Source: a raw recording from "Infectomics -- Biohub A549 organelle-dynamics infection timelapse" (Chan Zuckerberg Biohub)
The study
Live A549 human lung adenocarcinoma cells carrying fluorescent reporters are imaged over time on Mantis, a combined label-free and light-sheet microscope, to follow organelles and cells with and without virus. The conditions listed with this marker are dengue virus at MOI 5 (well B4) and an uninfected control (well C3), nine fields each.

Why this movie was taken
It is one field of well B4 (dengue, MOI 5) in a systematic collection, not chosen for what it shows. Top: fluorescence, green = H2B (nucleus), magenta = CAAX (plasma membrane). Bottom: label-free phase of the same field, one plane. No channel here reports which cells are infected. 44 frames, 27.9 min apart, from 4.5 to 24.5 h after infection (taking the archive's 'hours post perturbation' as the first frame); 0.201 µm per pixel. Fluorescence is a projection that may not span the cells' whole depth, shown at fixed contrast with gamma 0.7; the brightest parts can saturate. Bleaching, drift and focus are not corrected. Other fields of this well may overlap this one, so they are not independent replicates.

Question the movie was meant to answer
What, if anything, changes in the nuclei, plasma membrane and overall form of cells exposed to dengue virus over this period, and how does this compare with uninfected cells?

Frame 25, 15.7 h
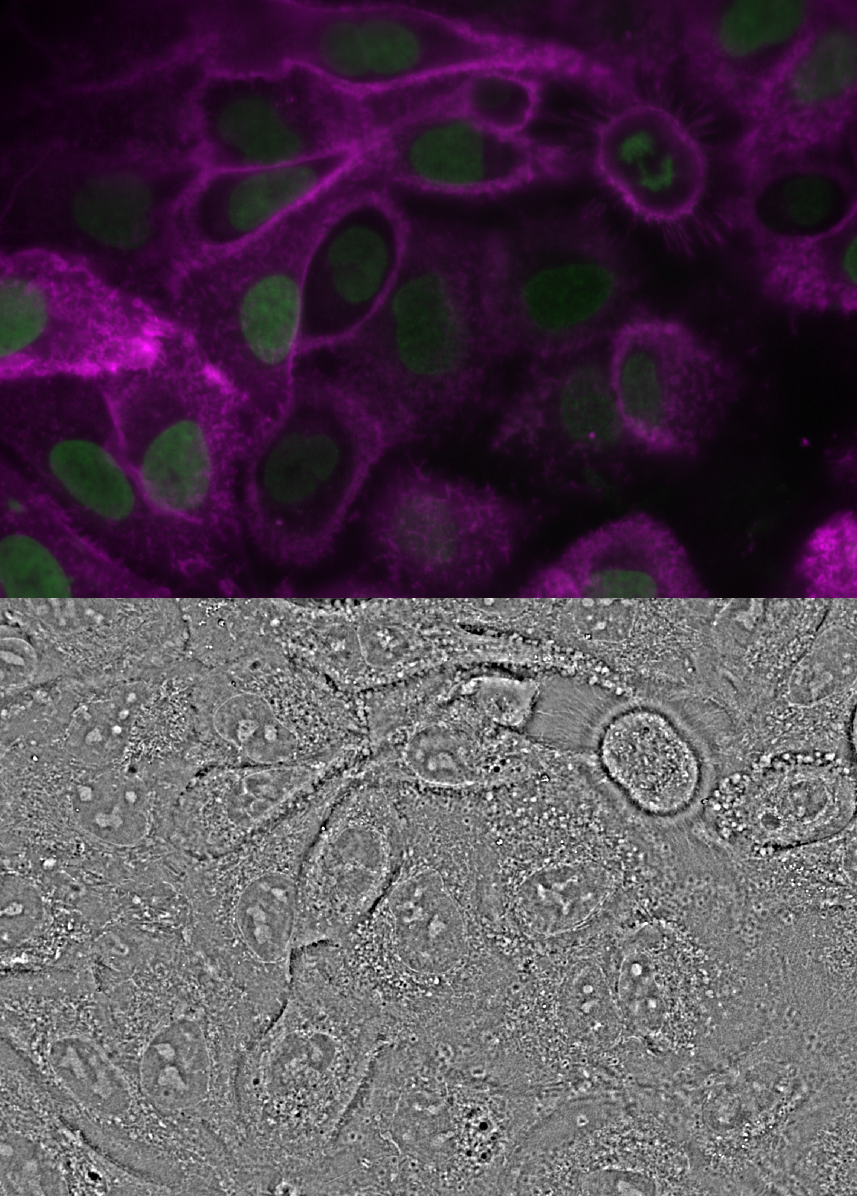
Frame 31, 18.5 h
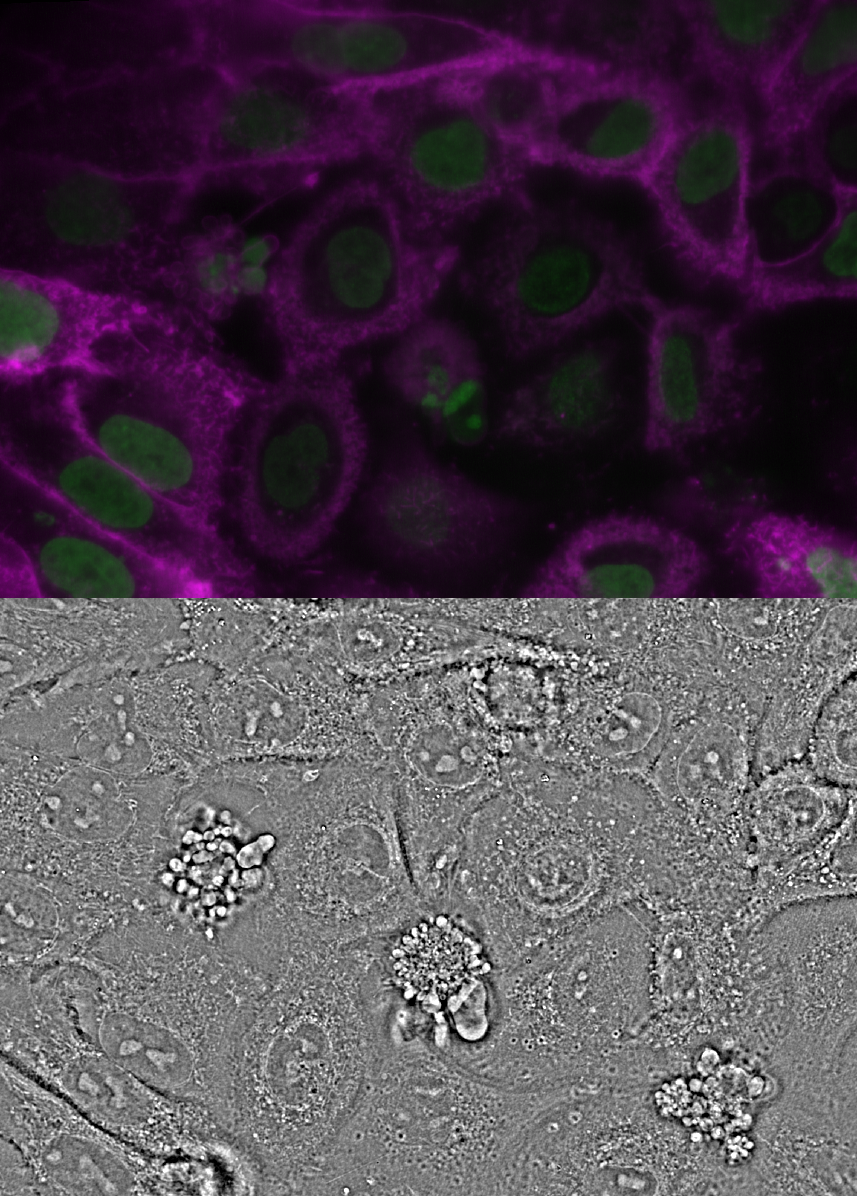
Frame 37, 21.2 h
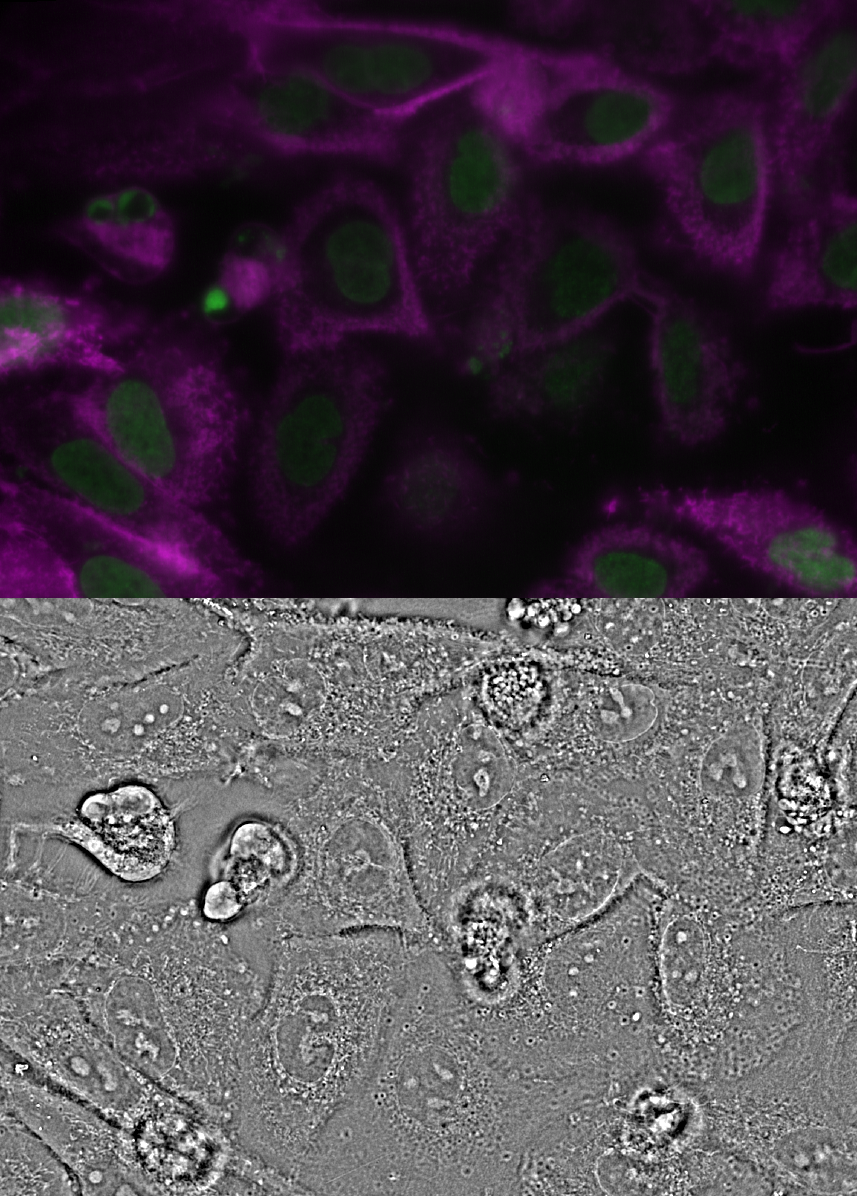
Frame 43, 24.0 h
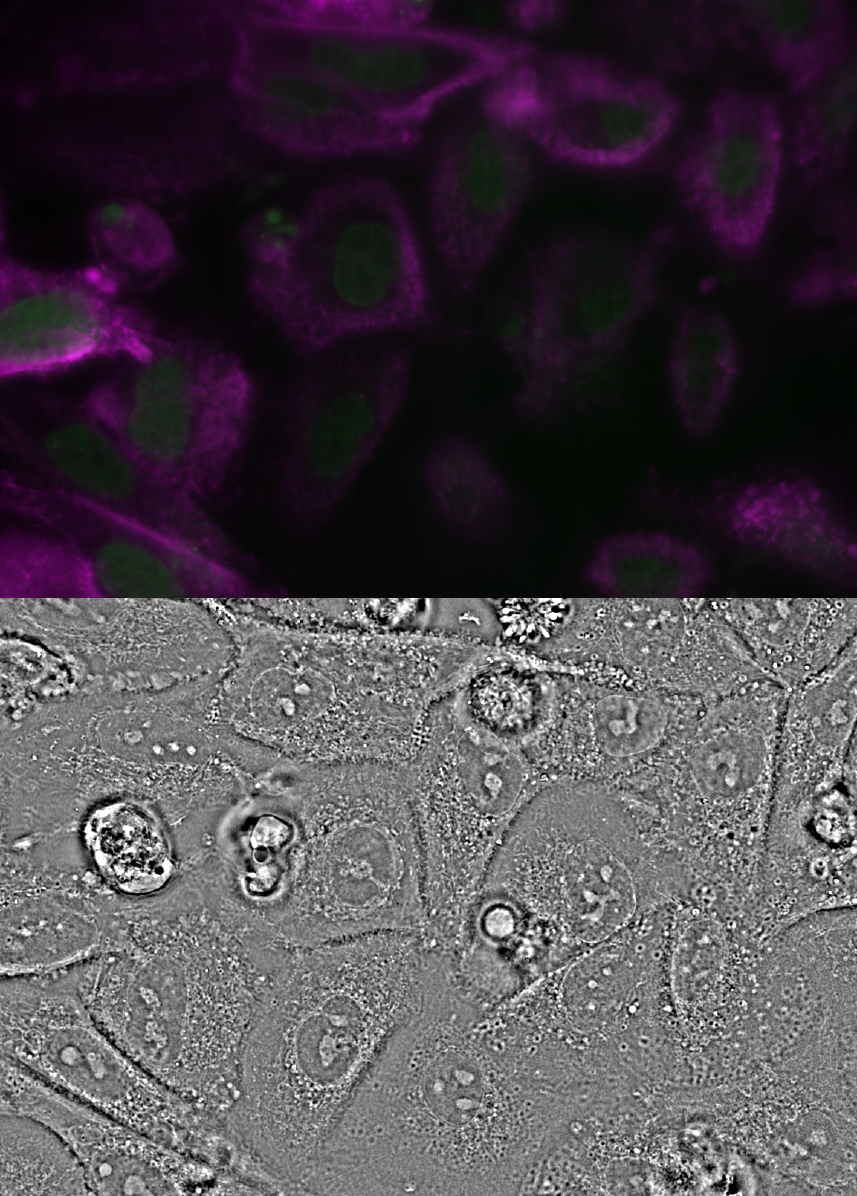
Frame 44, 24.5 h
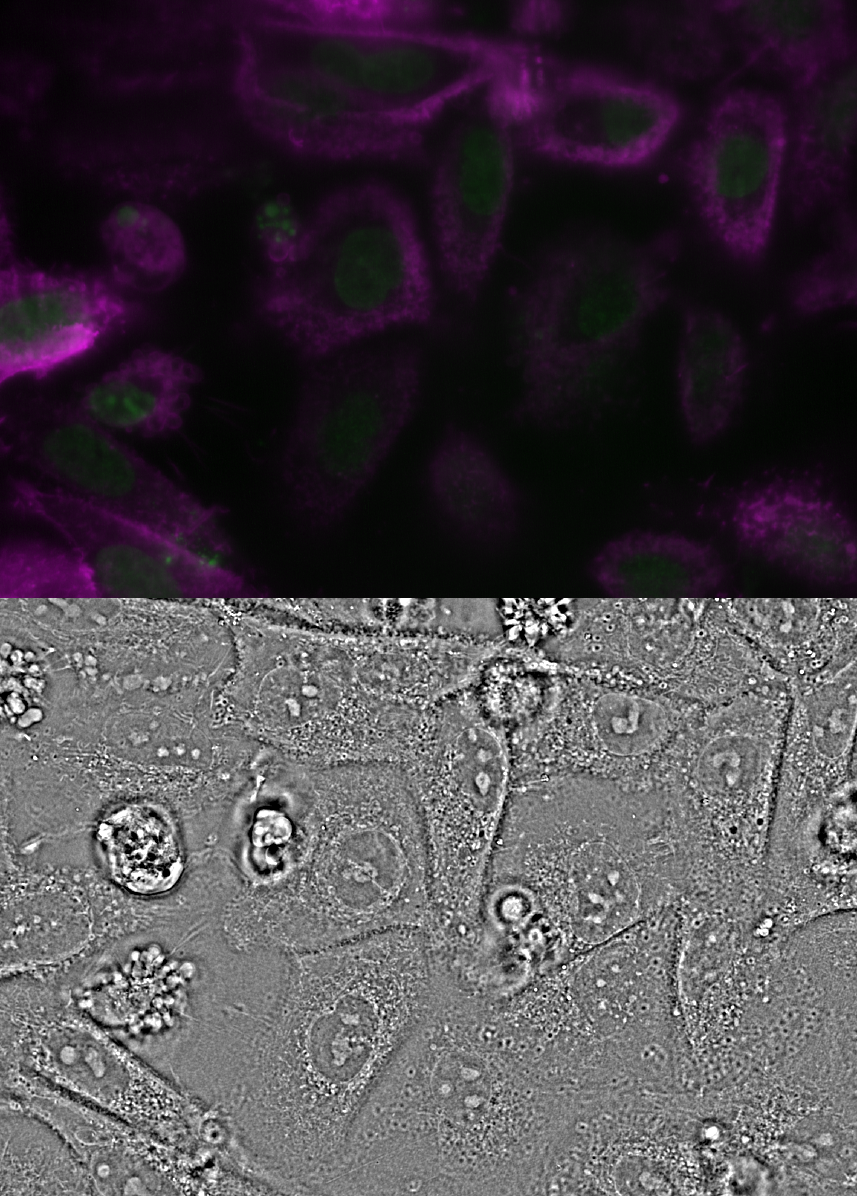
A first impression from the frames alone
Apoptosis starts as a burst at about 17.5-19.8 h after 13 h without a clear death, then slows. The frames show no clear blebbing death from 4.5 to 17.1 h. About seven cells in different places then collapse between 17.5 and 19.8 h. New clear deaths become sparse until a lower-left cell collapses at 24.5 h. A random constant hazard, such as accumulating light damage, would not be expected to give such a sharp start. A shared clock would fit: a synchronised first round of replication, a secreted death signal reaching threshold, or a field-wide event such as a medium or temperature change. According to the notes, two other fields of this well also start by 17.1 h and three uninfected fields show no such deaths. This is early beside the published report cited in the summary, of no obvious change in A549 cells at 28 h with dengue-2 at the same MOI. The link to infection is inference.

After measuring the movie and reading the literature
Dengue-exposed cells start dying after a delay
In one dish of lung cells given dengue virus, 28 clear blebbing deaths were seen in three films holding about 66 cells, none before 11 hours and the rest spread to the end of filming, while three films of one uninfected dish (about 41 cells) showed none; the sharp cluster of deaths at 17.5-20 hours is seen in only one film, and whether the virus causes the deaths was not tested.

First what could not be tested: nothing here marks infection, no inactivated-virus, mock-inoculum or unimaged well was available, and each condition is one well. The cause of death is therefore inferred.

The cells in this dengue field do die, and the deaths look apoptotic: a spread cell retracts within about one 28-minute interval, covers itself in blebs, and in the two cases checked in fluorescence the H2B-labelled nucleus breaks up. In all 44 frames I count nine clear deaths for about 22 nuclei: none by 17.1 h, six at 17.5-19.8 h, one at 21.2 h, two at 24.5 h, and three doubtful objects. The first reader's description of this field is right in outline.

The 'burst' does not hold across the well. The first clear death is at 11.0 h in B4_000001 (7 events) and at 12.4 h in B4_002000 (12 events). B4_002000 loses five more cells at 22.6-24.0 h, when the main field is said to be slowing. Pooled, 28 clear events fall 0, 3, 5, 10, 2 and 8 per period. Constant hazard fits poorly, so the delay is supported. Where the rate steps up is not settled: the fitted times shift with doubtful events, and the step near 17 h owes much to the main field itself. With a delay allowed, the main field's clustering is borderline (scan P 0.04-0.09; permutation P 0.03, uncorrected for selection by eye). Two results lean towards a burst: that permutation and the pooled dip at 20-23 h. A well-wide trigger is disfavoured because neighbouring fields were already dying; a local one is open.

Three uninfected fields, about 41 nuclei, show no blebbing death, viewed at about every second or third frame. In C3_001002, the one closest to B4 in starting brightness, two cells shrink late without blebbing. The other two are sparser and dimmer. A delay alone does not clear light damage, which can act through a threshold; only the uninfected fields argue against it.

Dengue-induced apoptosis is established. The nearest paper, PMC3966871, saw little death at 28 h in A549 at the same MOI, as unshown bulk morphology. PMC4697809 found viral reporter onset variable between cells and death not prominent, at low dose. Variable replication onset would explain scattered deaths. What is left as new is the per-cell timing in one well, with strain, dose and illumination unmatched. I judge it a further case of a known kind, delayed and asynchronous death, with one field that looks like a burst.

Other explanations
1. Well-wide synchronised event (medium or temperature change, or a secreted signal reaching threshold) at 17-18 h. For: pooled peak of 10 events at 17-20 h, dip to 2 at 20-23 h, fitted second step at f28. Against: deaths already under way in two fields at 11-12.4 h, only 2 events each there in f29-34; no frame-difference jump. About 10%. A local signal within the main field is not excluded.
2. Cumulative light damage crossing a threshold, alone. For: a threshold also gives a delay, so non-constant hazard does not rule it out, contrary to the first reader; all fields are imaged alike; B4 is brighter than two of the three C3 fields; two C3_001002 cells shrink late. Against: 0 of about 41 C3 nuclei bleb, including the one C3 field of matched brightness. No unimaged well. About 15% alone, more as a contributor.
3. Well difference (inoculum impurities, density, position). One well each; control got no virus or vehicle. Not testable. About 15%.
4. Mitotic rounding, drift or focus mistaken for death. Against: blebbed bodies persist for hours and H2B fragments in both cases checked. Below 5% for clear cases.
5. A true burst shared by chance with few cells: cannot be separated from sampling with 9 events.

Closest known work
Nearest: PMC3966871 (opened at passages): A549, DENV-2, MOI 5, 28 h; a stained sample is given as 100% infected, yet 'no obvious difference in the morphology', 'little cell death (data not shown)'. Same cells and nominal MOI; bulk look at one time, not filmed. Left as new: per-cell death times and a first-death time of 11.0-17.5 h by field. Strain, titration and illumination are unmatched, so the conflict may be trivial.
PMC4697809 (opened at passages): live imaging of A549 reporter cells with DENV-2; viral reporter takes about 20 h to become visible at low MOI, sooner at MOI 10, cell to cell variable; 'cell death was not prominent'. Does not time death.
PMC2045667 (opened at passages): A549 with DENV, UPR at 24 h; cites apoptosis as an established outcome of dengue infection; no kinetics.
PMC9640912 (opened at passages): 20 h live imaging of a DENV reporter; no death result in the passages returned.
PMC3847886 and PMC4823927 (not opened, search openings only): dengue-2 induces death pathways in HepG2; dengue-2 reproduces without triggering cell death.

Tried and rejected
Automated phase texture: rises in all B4 fields but also in control C3_001002 to a similar level (about 22%), so it does not measure death; this went against an automated contrast and I relied on events scored by eye. Overlap test by cross-correlation: no large overlap (phase peak 0.12 or less), but overlaps below about 8% cannot be excluded and no known overlapping pair served as positive control, so it is weak. Field-wide jump at f28-34: not found in frame difference. Checks looped over every folder and so also computed on a folder, other3, that I had not opened; two view requests made before opening folders other9 and other3 were refused, and I opened only other9 afterwards. I did not look at other3 and use nothing from it. The first reader's note of onset 'by 17.1 h' in other fields is true but late: first events are 11.0 and 12.4 h in the two I scored.
Could the data processing have produced it? Phase is one plane, so deaths above or below it, or outside the edges, can be missed or dated late; several events sit at edges (B4_000001 f15, main f34, f44), so onset could be somewhat earlier or the count incomplete. The fluorescence projection is not used for timing. No temporal averaging; 28-minute sampling sets the time error. Showing one field at a time makes 9 events look like a burst; pooling removes most of it.

